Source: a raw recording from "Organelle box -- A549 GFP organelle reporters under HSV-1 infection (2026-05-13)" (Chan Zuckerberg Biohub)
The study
Live A549 human lung adenocarcinoma cells, each well carrying one of eight GFP-tagged organelle markers, are filmed uninfected or with mCherry-tagged herpes simplex virus 1 (HSV-1) at MOI 3. The collection lets organelles, cell shape, nuclei and viral signal be compared over time.

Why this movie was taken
It is one of 15 infected fields of the COG8 marker, all in well C3; nine uninfected fields are in well D3. Fields of one well may overlap and are not independent replicates. Nobody chose it for what it shows. Top left: GFP-COG8 (Golgi marker), maximum projection that may not span the cells' whole depth. Top right: label-free phase reconstructed from brightfield, one plane. Bottom left: the virus's mCherry, which fills infected cells, one plane. Bottom right: Hoechst (DNA), one plane. Spinning-disk confocal, 0.352 µm per pixel. Eight frames, at 0, 3, 6, 9, 12, 15, 18 and 21 h after virus addition; cells can move, divide or detach unseen between frames. Contrast is fixed, with gamma 0.7 for fluorescence; the brightest parts can saturate. Bleaching, drift and focus are not corrected.

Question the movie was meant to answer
Do the COG8 signal, cell shape, nuclear DNA signal or viral mCherry change over 21 h after virus addition, and if so when and in which cells?

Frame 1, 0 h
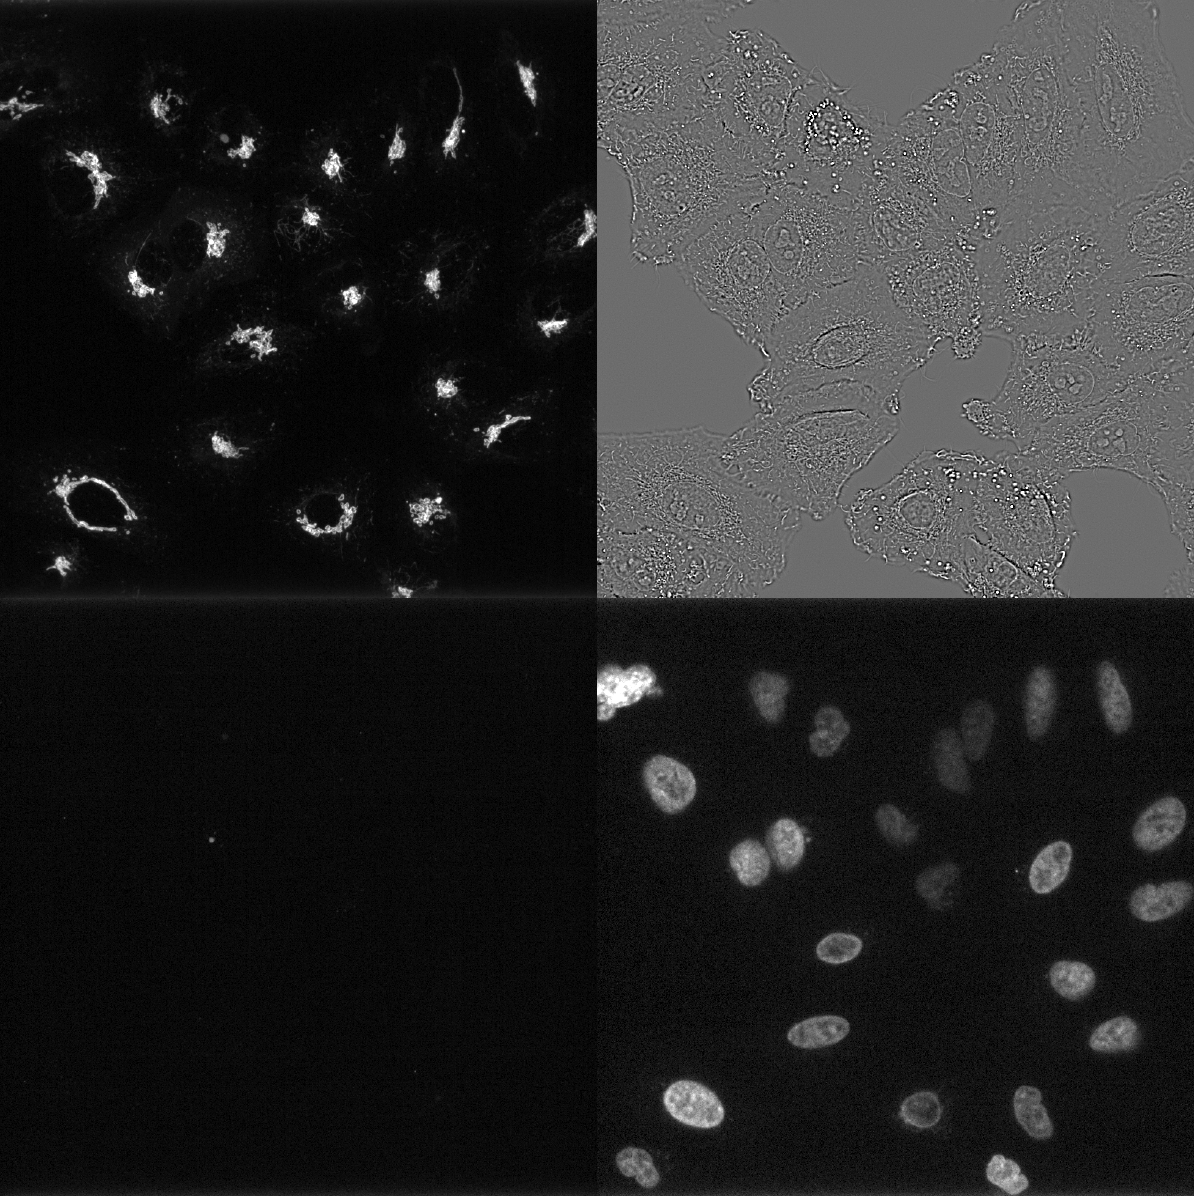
These A549 lung epithelial cells depend on the Golgi to process and sort proteins and lipids. COG8 belongs to the COG tethering complex, which guides vesicles recycling between cisternae and so keeps Golgi enzymes in place (PMC6771879); its GFP tag shows where COG8-bearing Golgi membranes lie, not how well they work. HSV-1 is known to deliver its genome to the nucleus, replicate there, and acquire its final envelope from trans-Golgi and endosomal membranes. The experiment asks how Golgi, nucleus and cell shape change as viral mCherry builds up.

At 0 h the cells look uninfected by this reporter: mCherry is essentially absent apart from isolated specks, as expected before viral genes can be expressed. Most Golgi are compact clusters or short ribbons beside one nucleus, the usual arrangement when microtubules gather the stacks near the centrosome. They already vary, however: two cells near the lower edge have Golgi wrapped around the nucleus, and uninfected wells hold similar arcs and rings, so a perinuclear ring alone cannot be read as a viral effect. The cells are flat and spread in an incomplete layer, and most nuclei are interphase ovals, a few of them lobed. One of the ringed cells has DNA signal concentrated at its nuclear rim, and a very bright, irregular DNA mass at the field edge is probably a dying cell or clump, present before infection could cause it.

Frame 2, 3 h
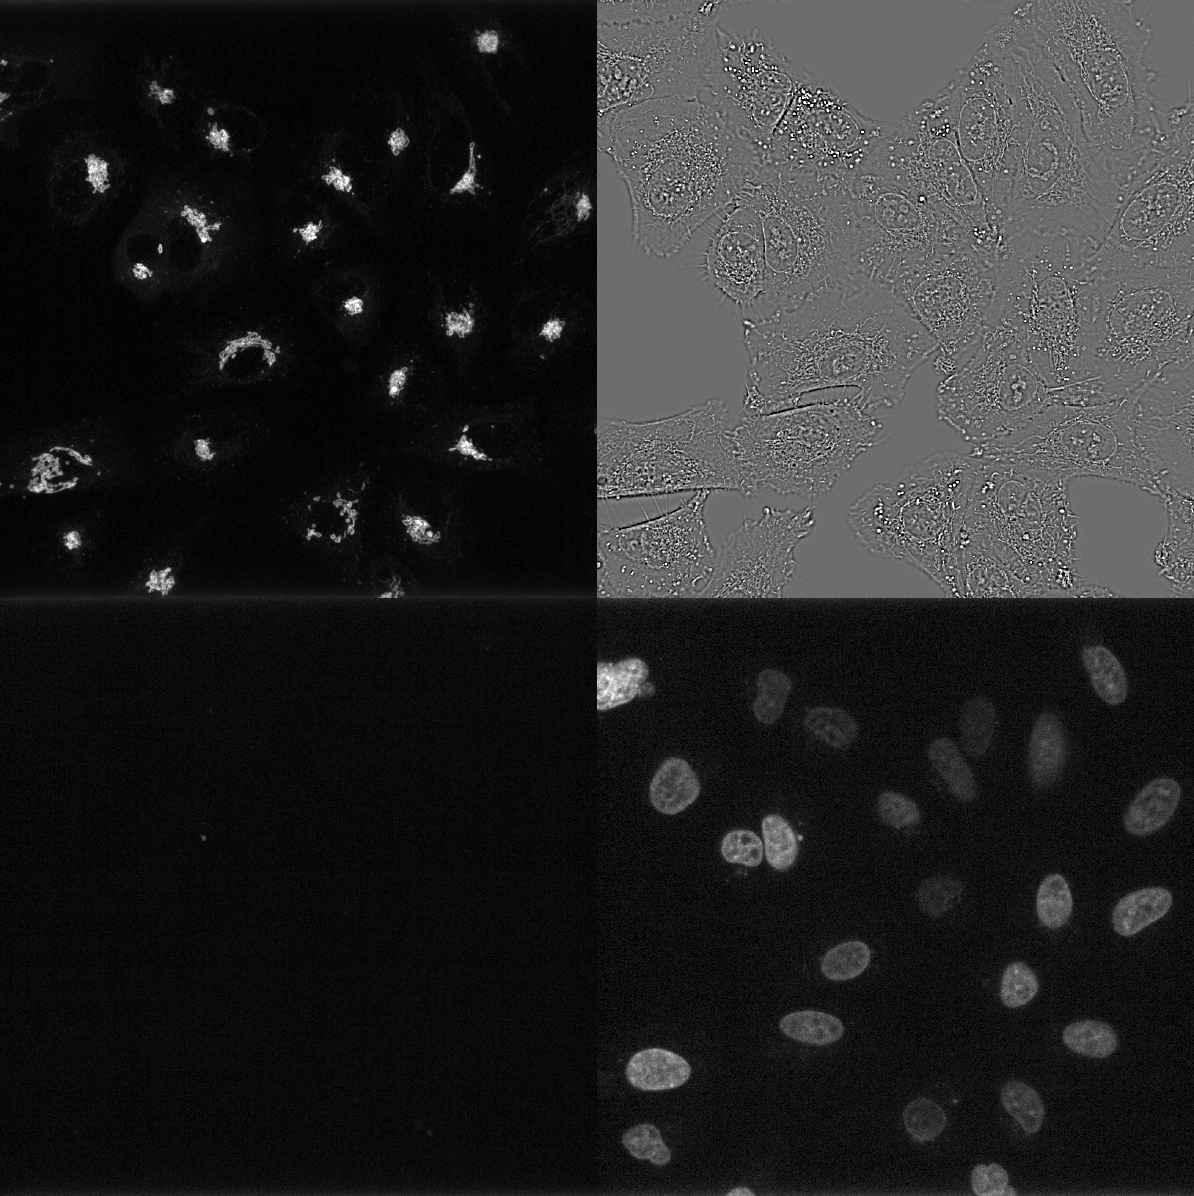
The virus has not yet made detectable reporter: mCherry stays absent across the layer at 3 h. In other HSV-1 infections, immediate-early and early genes are already active by now, so entry may have occurred unseen, because mCherry must be made, fold and mature before it shows.

The Golgi are remodelling in both directions, which argues against a shared viral effect. An extended Golgi at upper left has gathered into a compact cluster, while a central one has spread into an arc around its nucleus. The two perinuclear rings have also changed: one is now a looped ribbon over the nucleus, and the other has separated into rounded pieces, perhaps from loss of the links between stacks. That second cell looked unusual at 0 h, so infection need not be the cause.

Its nucleus now gives about half its earlier Hoechst signal, as nuclei across the field have dimmed, but its rim still stands out about as much from its interior, so its chromatin has not clearly relaxed. One of two paired nuclei now shows clear Hoechst-poor holes, probably nucleoli. That cell has drawn in, trailing retraction fibres beside a sharp border with its partner, so the pair are probably still two cells. Most others stay spread and motile, opening a gap at lower left.

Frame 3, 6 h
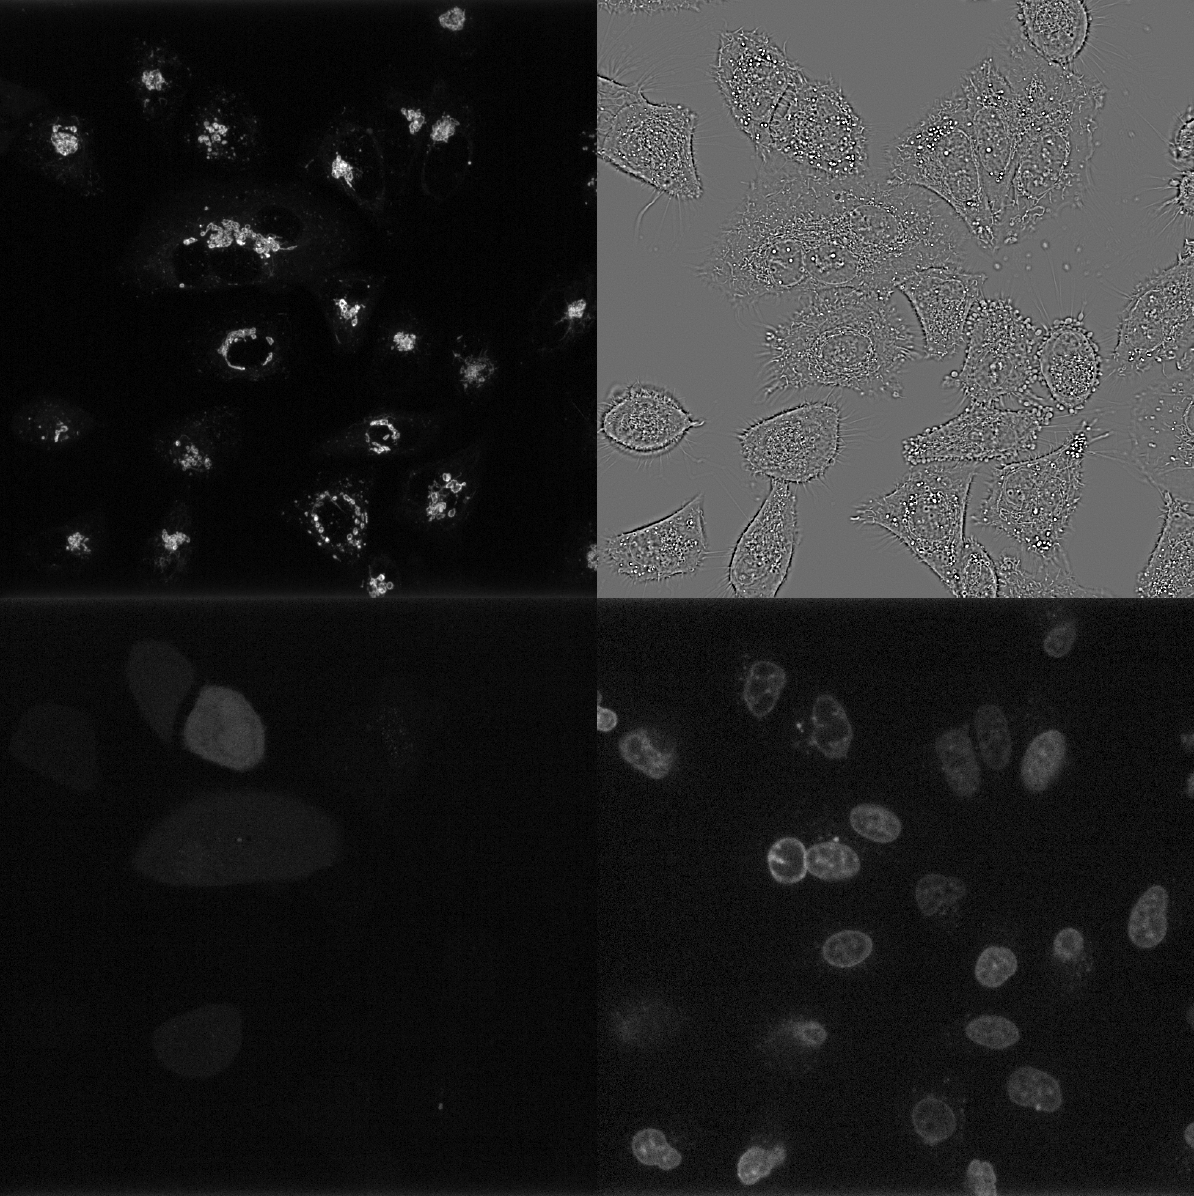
The infection has reached detectable viral expression, but unevenly. mCherry now fills at least five cells, brightest in one of the upper-left pair, perhaps reflecting different genome doses or start times; one upper-right nucleus shows only fine mCherry specks. In both of the upper-left pair and in one of the paired nuclei, DNA has been pushed to the rim, leaving a Hoechst-poor interior. This fits viral replication compartments displacing host chromatin, as known for HSV-1 (PMC6832731). Because that paired nucleus is the one I described at 3 h, its holes may have been early compartments rather than nucleoli.

The paired nuclei and a third now share one continuous mCherry-filled territory with their Golgi gathered together. Diffuse COG8, high only around the pair at 3 h, has also spread around the third nucleus, so their cytoplasms have probably mixed by cell fusion.

The brightest cell's Golgi has loosened into pieces, while the central arc has closed into a ring without detectable mCherry; either that cell's reporter lags or the ring is ordinary variation. Cells have retracted together, many still without reporter: they cover about 60% of the field, down from nearly 80%, leaving thin, probable retraction fibres and wider gaps. Uninfected layers fill in over these hours, so infection is the likely cause. Two at lower left have rounded, and their blurred nuclei have probably lifted out of plane.

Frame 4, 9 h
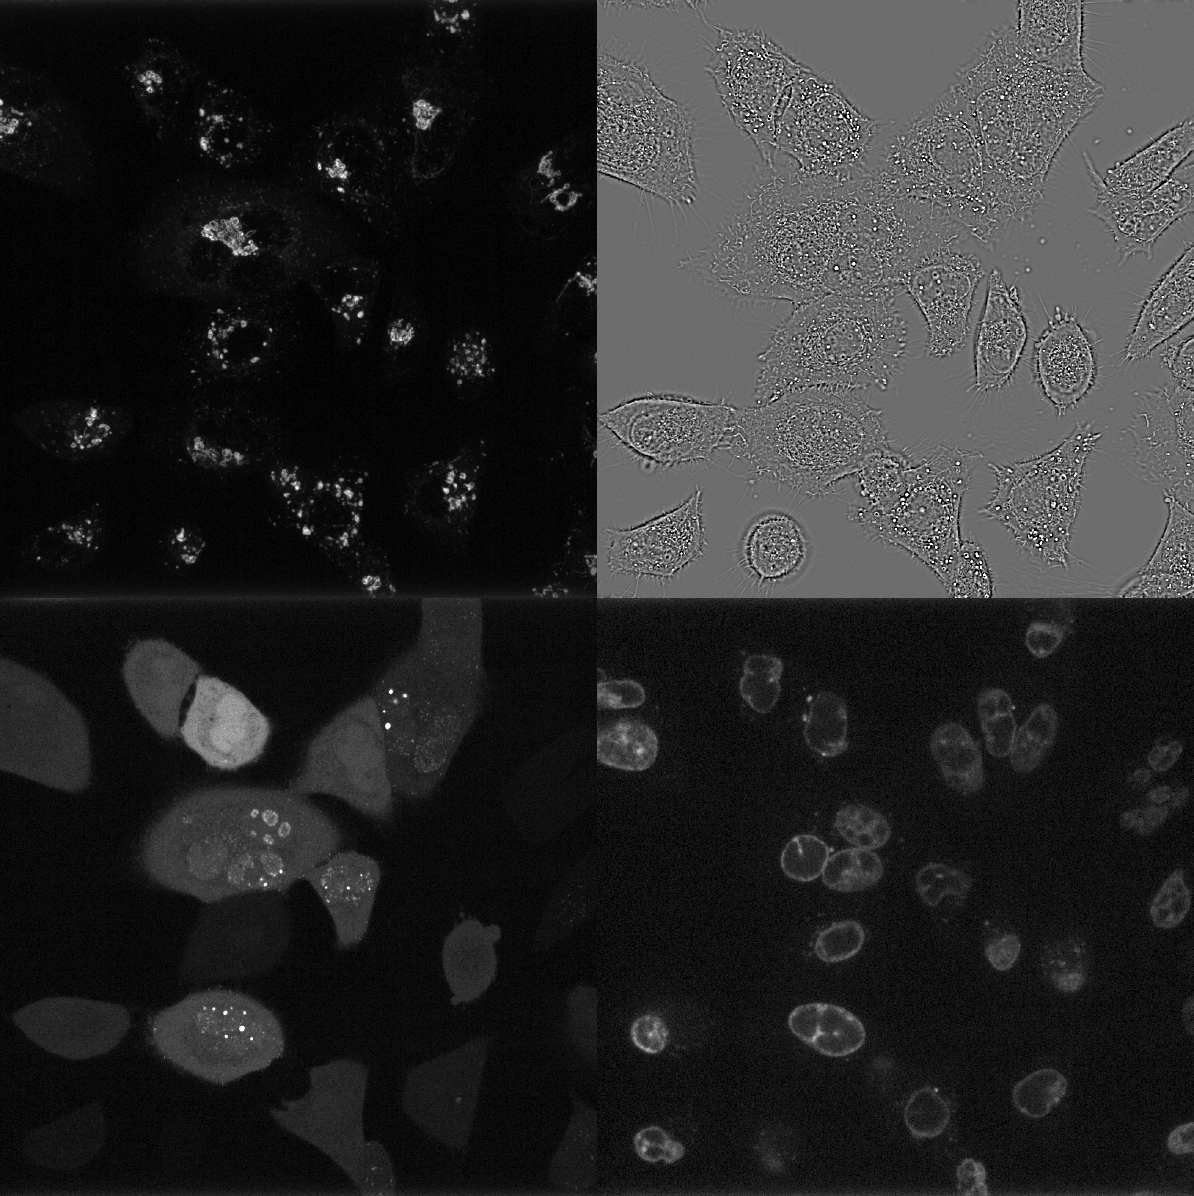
Infection has moved into strong viral expression across most of the layer. mCherry has risen in the cells already positive at 6 h and now appears, at varied levels, in most others.

Within several nuclei, mCherry also gathers into bright spots, and in one nucleus of the large fused-looking cell into rings. These overlie nuclei whose DNA has thinned inside and collected at the rim, so they are probably sites where viral protein accumulates or assembles near replication compartments, though aggregation is possible.

The central cell whose Golgi was a closed ring now has faint mCherry, rim-concentrated DNA and a Golgi broken into pieces, so it was probably already infected at 6 h with its reporter lagging. COG8 is also scattering in other positive cells, yet the fused-looking cell's Golgi has drawn into one mass. At upper right, two nuclei now share one mCherry territory, and their two separate Golgi have become one cluster, probably a second fusion. The left-edge cell likewise now spans two nuclei at one mCherry level, perhaps a third, though its second nucleus entered from outside the field.

Both cells rounded at 6 h have respread, at least partly, so rounding was reversible; another has now rounded with little mCherry.

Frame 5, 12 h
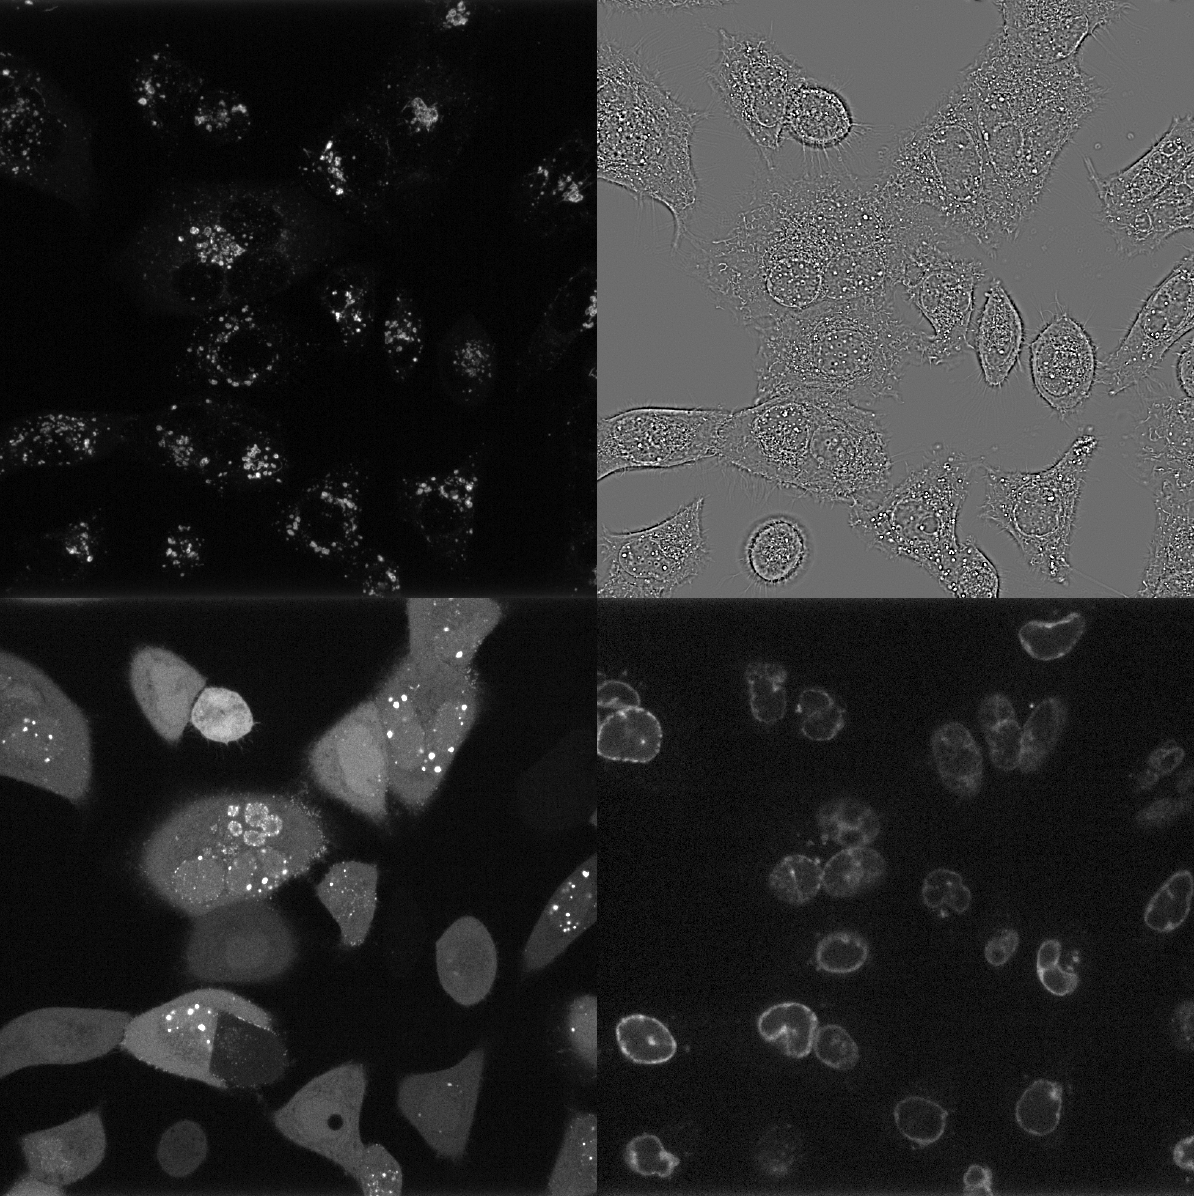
The infection is advancing through the nucleus and the Golgi together, in cells that started at different times. Chromatin has been pushed to the edge in more nuclei: the one at the left edge, still speckled with DNA at 9 h, is now a hollow rim, as expected if replication compartments have grown. Bright nuclear mCherry spots now appear in that cell and have multiplied at upper right, while the fused-looking cell's rings are larger and more granular.

That cell's Golgi mass has broken into small rounded bodies, so its gathering was temporary. COG8 has also scattered in the left-edge cell and in a spindle-shaped cell with almost no mCherry, so reporter level still doesn't predict Golgi state.

The brightest upper-left cell has rounded, while the fused-looking cell stays flat. The lower cell rounded at 9 h now has mCherry, so it was probably infected. A weakly positive neighbour has apparently moved against the lower bright cell; their sharp boundary shows that contact has not brought fusion here.

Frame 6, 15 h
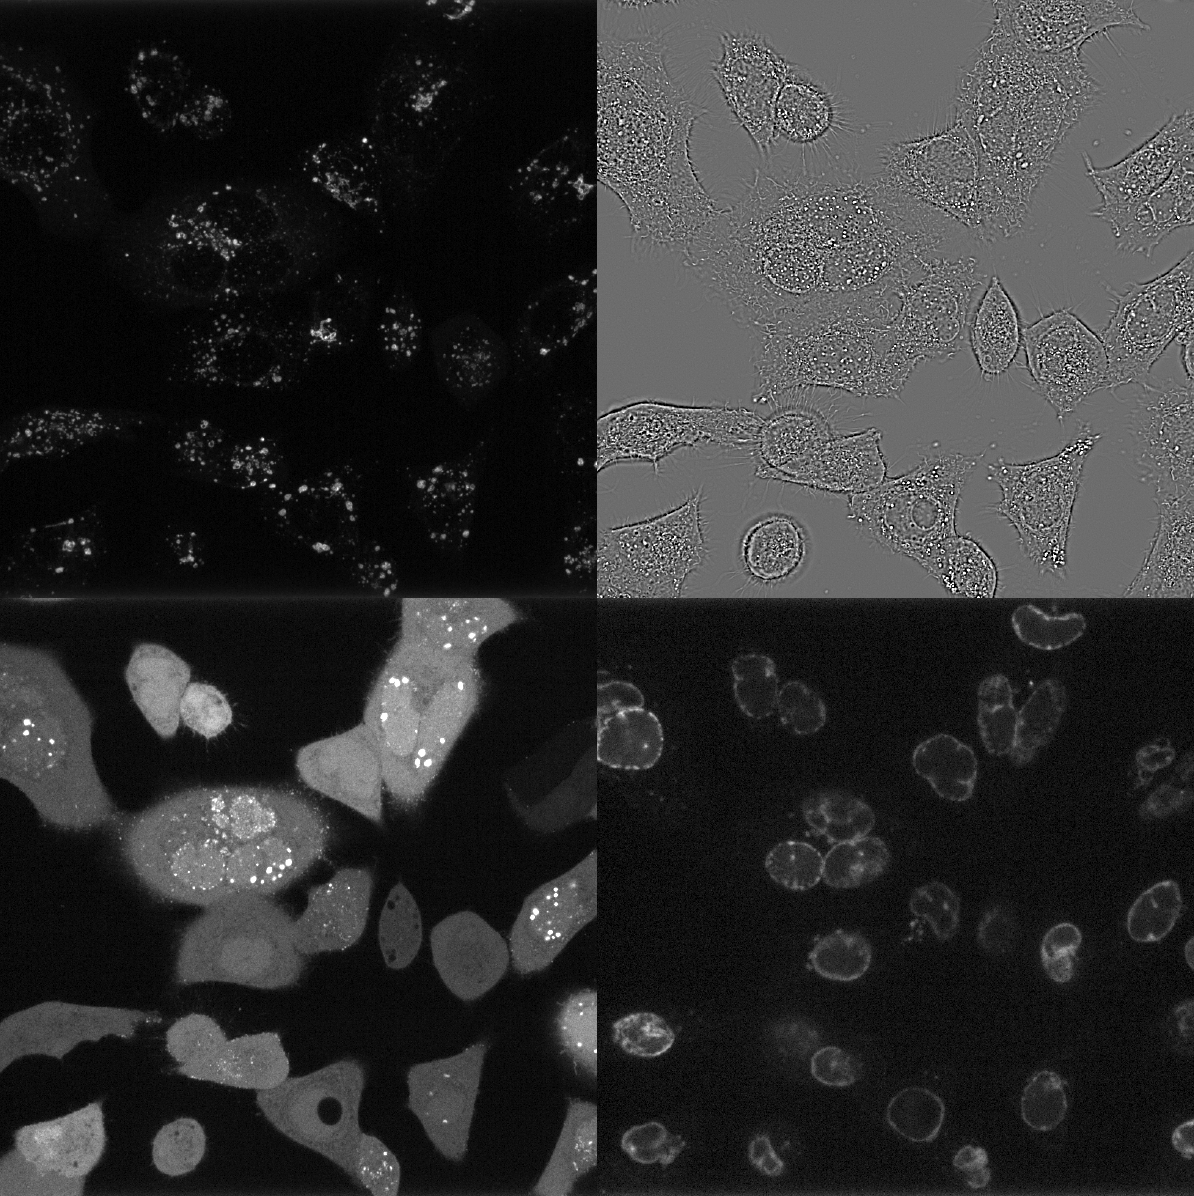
Viral expression is now catching up in late-starting cells. The weakly positive neighbour of the lower bright cell has risen about fourfold since 12 h, while the bright cell has stayed nearly level, so mCherry now reads alike across both. A fusion pore could even out two cytoplasms, but the donor should then dim, and phase still shows two bodies; the neighbour's own expression is the simpler explanation. The bright cell's nuclear spots are no longer visible, but its nucleus has blurred, probably because that side rounded out of plane. The spindle-shaped cell has also switched on mCherry, so its earlier Golgi scattering probably reflected infection with a lagging reporter.

In the large fused-looking cell, the separate nuclear rings have given way to one big granular body and a few small ones, while chromatin there is more clearly at the rim. Small HSV-1 replication compartments are known to coalesce into larger ones (PMC6832731), and this fits. In the formerly ringed cell at the lower edge, whose DNA was already at its rim at 0 h, a round body lacking mCherry within the nuclear outline has widened from about 6 to 10 µm; it is also poor in DNA, so it could be a vacuole pressing into the nucleus.

COG8 has dispersed further in the left-edge cell and the central formerly ringed cell, and has broken up beside the upper-right fusion. Yet the spotted cell beside the spindle, whose Golgi was in separate pieces at 12 h, has gathered most of it into one cluster, so fragmentation can still partly reverse.

